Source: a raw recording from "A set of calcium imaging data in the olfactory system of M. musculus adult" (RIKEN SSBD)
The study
In vivo two-photon GCaMP imaging of the adult mouse olfactory system, from sensory neurons to mitral/tufted cells, comparing activity during nasal airflow (natural breathing, artificial sniffing or continuous flow) and during odors at several dilutions.

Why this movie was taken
It is one recording of a collection spanning dilutions and airflow types, not picked for what it shows, and may be uneventful. It films mitral/tufted cells (dendrites in glomeruli, inferred) during amyl acetate 1:100000 with periodic airflow, one artificial sniff per 0.6 s (odor and airflow inferred from labels; a companion recording has continuous airflow). GCaMP variant and mouse genotype are not given. Both panels show the same 509 x 24 µm strip. Top, gray: fluorescence. Bottom: dF/F against the mean of 41-46 s; black no change, red +30%, yellow +80%, white +150% or more, blue -25%, cyan -50%. 188 frames, 0.106 s apart, each the mean of 3 scans, cover 41.0-60.8 s of 315 s. The first of six odor presentations is put at about 48 s, inferred from other signals in the series, not recorded. The dF/F is blurred (4 µm); there is no motion, bleaching or detector-offset correction, so drift can look like signal.

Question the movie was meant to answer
Does calcium in the strip change with the sniff cycle or around the odor, and if so where and when?

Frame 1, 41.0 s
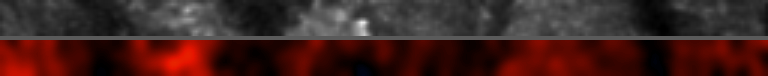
The strip probably crosses several glomeruli of the olfactory bulb, where axons of sensory neurons sharing one odorant receptor release glutamate onto the apical tuft dendrites of mitral and tufted cells. GCaMP in those dendrites reports calcium entering with synaptic drive and spikes, while local interneurons restrain and time the response. In other work, many mouse sensory neurons also respond to the mechanical force of airflow, so each sniff can rhythmically drive mitral/tufted cells without odor. Here artificial sniffs arrive every 0.6 s, and a very dilute amyl acetate will probably join them near 48 s, testing whether so weak an odor changes the amplitude or timing of that rhythm.

About 7 s before the inferred odor, the dendrites are already unevenly active: calcium is around 30% above the 41-46 s mean in one textured, glomerulus-like patch and more weakly raised in several others, while the dim gaps between them, possibly vessels or interglomerular tissue, stay near baseline. The brightest small structure, perhaps a soma or dense process, is unchanged, so resting brightness does not predict activity. This pattern would fit the high phase of a sniff response in some glomeruli, but one frame cannot separate that from spontaneous activity or tissue movement.

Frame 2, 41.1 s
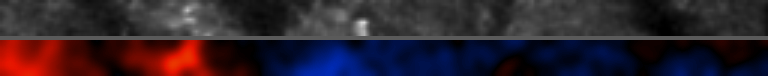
The glomeruli split within about 0.1 s. The glomerulus-like patch that was most active and its neighbour at the near end of the strip hold calcium raised, with parts around 30% above the mean, the neighbour having risen slightly. Most tissue beyond them falls from modestly raised to below the mean, deepest beside the brightest structure, where calcium drops from about 7% above to 12% below and raw fluorescence also dims.

One reading is that glomeruli, each driven by its own receptor type, are at different phases of the sniff cycle: drive persists in two while the others enter a trough, perhaps helped by periglomerular and granule cell inhibition. The drop is fast but not impossibly so. Inhibition can stop calcium entry at once, and a fast indicator such as GCaMP6f releases calcium with a half-time near 60 ms at body temperature in vitro (PMC5138832), although the variant here is unknown. The dim gaps change by only a few percent. A small tissue shift with heartbeat or breathing could still contribute. Only recurrence every 0.6 s would favour sniff-locked calcium, and no odor is expected yet.

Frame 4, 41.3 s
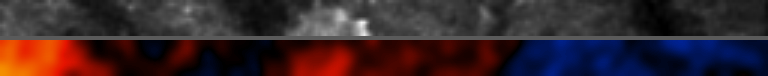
The glomeruli now change in opposite directions, as expected if each follows its own sensory input. In the glomerulus-like patch at the near end, calcium keeps climbing, to about 40% above the mean on average and over 50% in its most active part. Its textured neighbour falls back close to the mean, mostly within the first 0.1 s. The patch beside the brightest structure stays about 15% low, then jumps to about 17% above the mean in one frame, more in its core, with raw fluorescence brightening too. Adjoining tissue rises weakly, up to a sharp border with the next large patch, which stays below the mean.

The jump is fast enough for a burst of glutamate-driven dendritic calcium entry. The brightest structure brightens along with its surroundings without moving, so it is probably an active process or soma and not a fixed landmark. Its stable position, the nearly unchanged dim gap and the opposite changes along the strip explain poorly as a uniform tissue shift, so the motion reading weakens, though a local focus change remains possible. Less than half a sniff cycle has passed, so staggered airflow responses are plausible but unproven.

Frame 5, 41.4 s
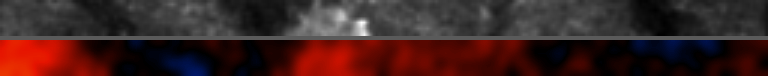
The rise in calcium now spreads to the far glomeruli while the near-end one has passed its peak, so the patches look staggered in time rather than simply active or silent. Beside the brightest structure, calcium holds at about 20-25% above the mean without another large jump, and the adjoining tissue climbs to roughly 12%. The large far patch recovers from about 8% below the mean to just above it, about one frame later. Meanwhile the near-end patch eases from about 40% to under 30%, and its neighbour slips to its mean.

Mitral and tufted dendrites receiving airflow input at different delays could produce this sequence, with interneuron inhibition probably helping to set those delays. The far patch's recovery may only be release from a trough, or tissue returning into focus, since it has not clearly exceeded its mean. A sniff-locked rise should peak and recur about 0.6 s later, which has not yet been tested.

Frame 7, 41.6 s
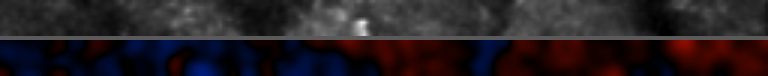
The rise in calcium ends at different times along the strip, which keeps the staggered-glomeruli reading alive. In the near-end patch, calcium falls steadily from nearly 30% above the mean to about 10%, then slightly below it. Beside the brightest structure it stays near 20% for one more frame, then drops just below the mean. The adjoining tissue climbs to about 20% before falling to about 5%. The large far patch reaches about 8% and stays slightly raised, so it did exceed its mean, though weakly.

Weakening receptor-neuron input, with interneuron inhibition cutting off further calcium entry, could end each rise, leaving extrusion and GCaMP unbinding to shape the fall. The abrupt drops may also include tissue movement, since a narrow dim border dips too.

About one sniff cycle has passed, yet the textured patch that began nearly 20% above its mean is now a few percent below it. That argues against a strict 0.6 s repeat of that first rise, although one cycle cannot exclude sniff-locking there or elsewhere.

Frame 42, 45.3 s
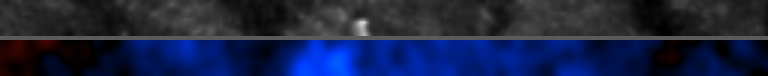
The glomeruli cycle through staggered calcium rises about every 0.6 s before the odor is expected, so airflow alone is now a plausible pacemaker. The widespread low at 45.3 s, deepest beside the brightest structure (about 25% below the mean), is a trough like the one 0.5 s earlier. Between them, the patch beside that structure rises first, to about 15%; the large far patch follows a frame later at nearly 20%, and the textured patch peaks last, near 10%. The first patch is already falling while the far one stays high. In the companion recording with continuous airflow, the patch beside the brightest structure shows almost no such rhythm.

Different receptor-neuron latencies, plus interneuron inhibition, probably set this order. The far patch responds more strongly than in the first cycle. The near-end patch keeps another tempo: it surged again to nearly 30% at 42.6 s, sank almost 20% below its mean by 44.2 s, and now hovers around it. The textured patch's rise weakens my earlier argument against sniff-locking there. Sideways tissue movement is too small to make these swings, and staggered timing fits poorly with shared movement, though local focus changes remain possible.

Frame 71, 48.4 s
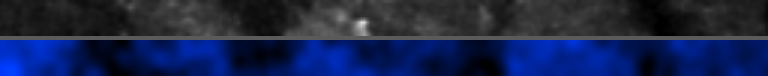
The glomeruli keep following the airflow rhythm past the inferred onset, with no clear odor response by 48.4 s. Beside the brightest structure, calcium has peaked about every 0.6 s since 45.3 s, at 13-19% above the mean, as before. The large far patch usually follows about a frame later; it was strongest at 45.7 s, near 25%, with the textured patch next at nearly 20%.

In the latest cycle, calcium rises first beside the brightest structure and in the adjoining tissue, to about 15%. The textured patch joins weakly a frame later, near 5%, and the large far patch last, near 8% and 0.2 s behind the first. Repeated order supports glomerulus-specific input latencies, although airflow-locked focus changes could still contribute.

The far patch's small peak lies within its usual variation, so it is not evidence of odor suppression. Odor may not yet have reached the receptor neurons, or may be recruiting too few of them.

The near-end patch rose briefly by about 15% at 46.6 s, then declined to roughly 17% below its mean by 48.4 s. Its early bursts raised that mean, so this probably reflects lost spontaneous drive or slow drift rather than odor-evoked inhibition.

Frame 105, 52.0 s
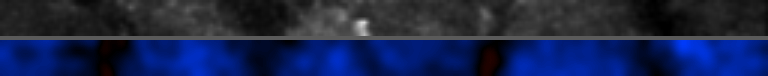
The odor now probably reaches the bulb and drives two glomeruli far beyond the airflow rhythm. Calcium starts up at 48.9 s in the textured patch and the far end beyond the dim gap, and 0.1 s later both exceed +110%. Each surges twice, near 49.2 and 49.7 s, about one sniff apart, with the textured patch past the +150% display limit, and returns to its mean by 50.5-50.7 s. Strong glutamate release from matching receptor neurons is the likely cause. The companion recording shows the same pair of surges in the same two places under continuous airflow, so odor pulsing, not sniffing alone, may create the pair.

The large far patch follows both surges, peaking near 60% and 50% against about 25% at most before. The tissue beside the brightest structure simply keeps its rhythm. The adjoining tissue instead loses its sniff peaks, then overshoots to nearly 30% at 50.4 s. Lateral inhibition with rebound could do this, but so could a fall and return of its own glutamate input.

The near-end patch rises to about 25% at 50.3 s. By 50.9 s the two strong responders sink about 10% below their means and stay low to 52.0 s, while the ordinary relay resumes elsewhere.

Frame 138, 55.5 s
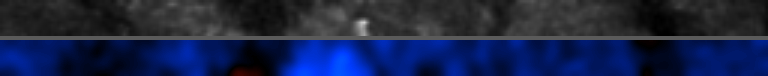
The two glomeruli that responded strongly to the probable odor now recover, while airflow keeps pacing the strip. The textured patch is still about 20% below its mean and the far end about 13% below in the strip-wide trough at 52.5 s. Both regain their means by about 54 s, the textured patch reaching 10%. A lingering loss of receptor-neuron input or slow inhibition could hold them down; the textured patch's sniff ripple continues through the low, so their drive was reduced and not abolished.

Lows 0.5 s apart bracket the last cycle, the deeper one about 23% below the mean beside the brightest structure. The near-end patch leads, at about 14% above its mean, with the adjoining tissue at 8%. The patch beside the brightest structure reaches 9% a frame later and the large far patch 12% a frame after that, all within their pre-odor range, so no continuing odor drive is needed. The near-end patch has fallen below its mean by then. Its irregular timing does not fit a fixed airflow latency; irregular receptor-neuron drive or variable inhibition might. Movement could still add to the shared lows, but not easily to opposite changes across the strip.

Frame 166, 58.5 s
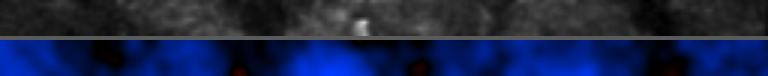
Airflow still paces the glomeruli about 9 s after the odor surge, with no further change that needs odor. In this stretch the far patch's peaks stay modest, between 7 and 13%, while the patch beside the brightest structure varies from about 5 to 20%. Strip-wide lows about 0.5 s apart bracket the latest cycle, each nearly 20% below the mean beside that structure.

Calcium rises there first, to about 11% above the mean. The adjoining tissue peaks a frame later near 17%, alongside the large far patch near 12%, and both stay raised after the first patch has dropped below its mean. The adjoining tissue led in an earlier cycle, so these neighbours probably have separate inputs whose relative timing shifts. The brightest structure rises and falls with its surroundings, so it does not serve as a check on focus; the staggered peaks are the better argument against one shared movement.

The near-end patch is slightly raised only as the preceding cycle ends, then sinks to about 13% low, so its drive remains irregular. The textured patch barely regains its mean, though it had reached about 10% near 57.0 s. All peaks lie within the pre-odor range.

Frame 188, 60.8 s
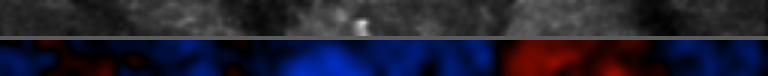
The glomeruli end the recording still paced by airflow, with one lagging its neighbour through a whole cycle. Beside the brightest structure, calcium bottoms near 20% below the mean, peaks about 11% above it and is low again 0.5 s later, one sniff within the frame timing. The large far patch bottoms one frame later, also about 20% low, and peaks 0.2-0.3 s later near 15%. At 60.8 s it remains raised while the first patch is about 15% low, with a sharp border between them. A delayed trough as well as peak suggests later receptor-neuron input, perhaps shaped by inhibition, and is hard to explain by shared movement, though local focus shifts remain possible.

Earlier in this stretch the far patch reached 22% at 58.9 s and the textured patch 20% at 59.5 s, so both glomeruli still respond strongly to some sniffs. Tissue at the near-end patch's border rises around 60.1 s and more weakly at 60.7 s, so drive there may be sniff-linked but variable.

Amplitudes and order match pre-odor cycles about 10 s after the surge. The strong odor response has therefore left no lasting change in the airflow rhythm that these cycles reveal; a weak one would need averaging across sniffs and presentations.

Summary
Receptor-neuron axons excite mitral/tufted dendrites within glomeruli, interneurons restrain them, and GCaMP reports the resulting calcium. From 41 s to 60.8 s, calcium in most patches rose and fell every 0.6 s, in step with the artificial sniffs. The tissue beside the brightest structure usually peaked first, swinging about 17-19% around its mean, and the large far patch followed about 0.1 s later, probably through different input latencies. The near-end patch was irregular.

At 48.9-49.0 s, about 1 s after the inferred onset, calcium leapt above +110% in the textured patch and in the far end beyond the dim gap. Each surged twice, near 49.2 and 49.7 s, and returned to its mean by 50.5-50.7 s. The large far patch followed both surges, to about 60% and 50%. The adjoining tissue lost its sniff peaks meanwhile, then overshot to nearly 30% at 50.4 s, while the patch beside the brightest structure kept its rhythm. Odor-driven glutamate release is the likely cause of the surges. The two strong responders then averaged about 11% below their means until nearly 53 s, and recovered by about 54 s.

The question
Yes to both halves, for this one presentation. The rhythm has a 0.6 s period before and after the odor in every patch except the near-end one. The companion recording with continuous airflow lacks it, which ties it to the periodic flow. Sideways movement is under 0.3 µm and could change the patch averages by less than 1%; the staggered timing argues against one shared focus change, without excluding local ones.

The odor response occupies 48.9-50.7 s, strongest in the textured patch and the far end, moderate in the large far patch, and a probable suppression in the adjoining tissue. The companion shows a similar twin surge in the same two places, which supports an odor origin and means the pair of peaks does not require sniff pulses. Odor timing is inferred, and the display limit hides the textured patch's true peak. The airflow rhythm was similar in size before and after.

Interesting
1. The two strong responders stay low for about 2 s after the surge, lower than in any comparable stretch away from the odor. The companion shows no such dip after its surges. Receptor-neuron adaptation, after-hyperpolarization or inhibition could cause it. I am fairly sure of the dip, unsure of its cause. Test: average all six presentations under both airflows, then image receptor-neuron terminals.

2. The adjoining tissue is depressed during the odor and rebounds after it. Lateral inhibition is one reading, but in other work suppressed mitral/tufted calcium nearly always came with suppressed glutamate input (PMC8059884), so reduced excitation is as likely. Moderate confidence, one trial. Test: image glutamate and calcium together, and block GABA receptors locally.

3. The large far patch responds to odor under periodic airflow but hardly at all in the continuous companion, and it lags the tissue beside the brightest structure through most cycles. Sniff pulses may help weak odor input cross threshold there, and neighbouring glomeruli may carry a latency code for airflow. Low to moderate confidence. Test: repeat at several dilutions and sniff periods, measuring phase over all cycles.

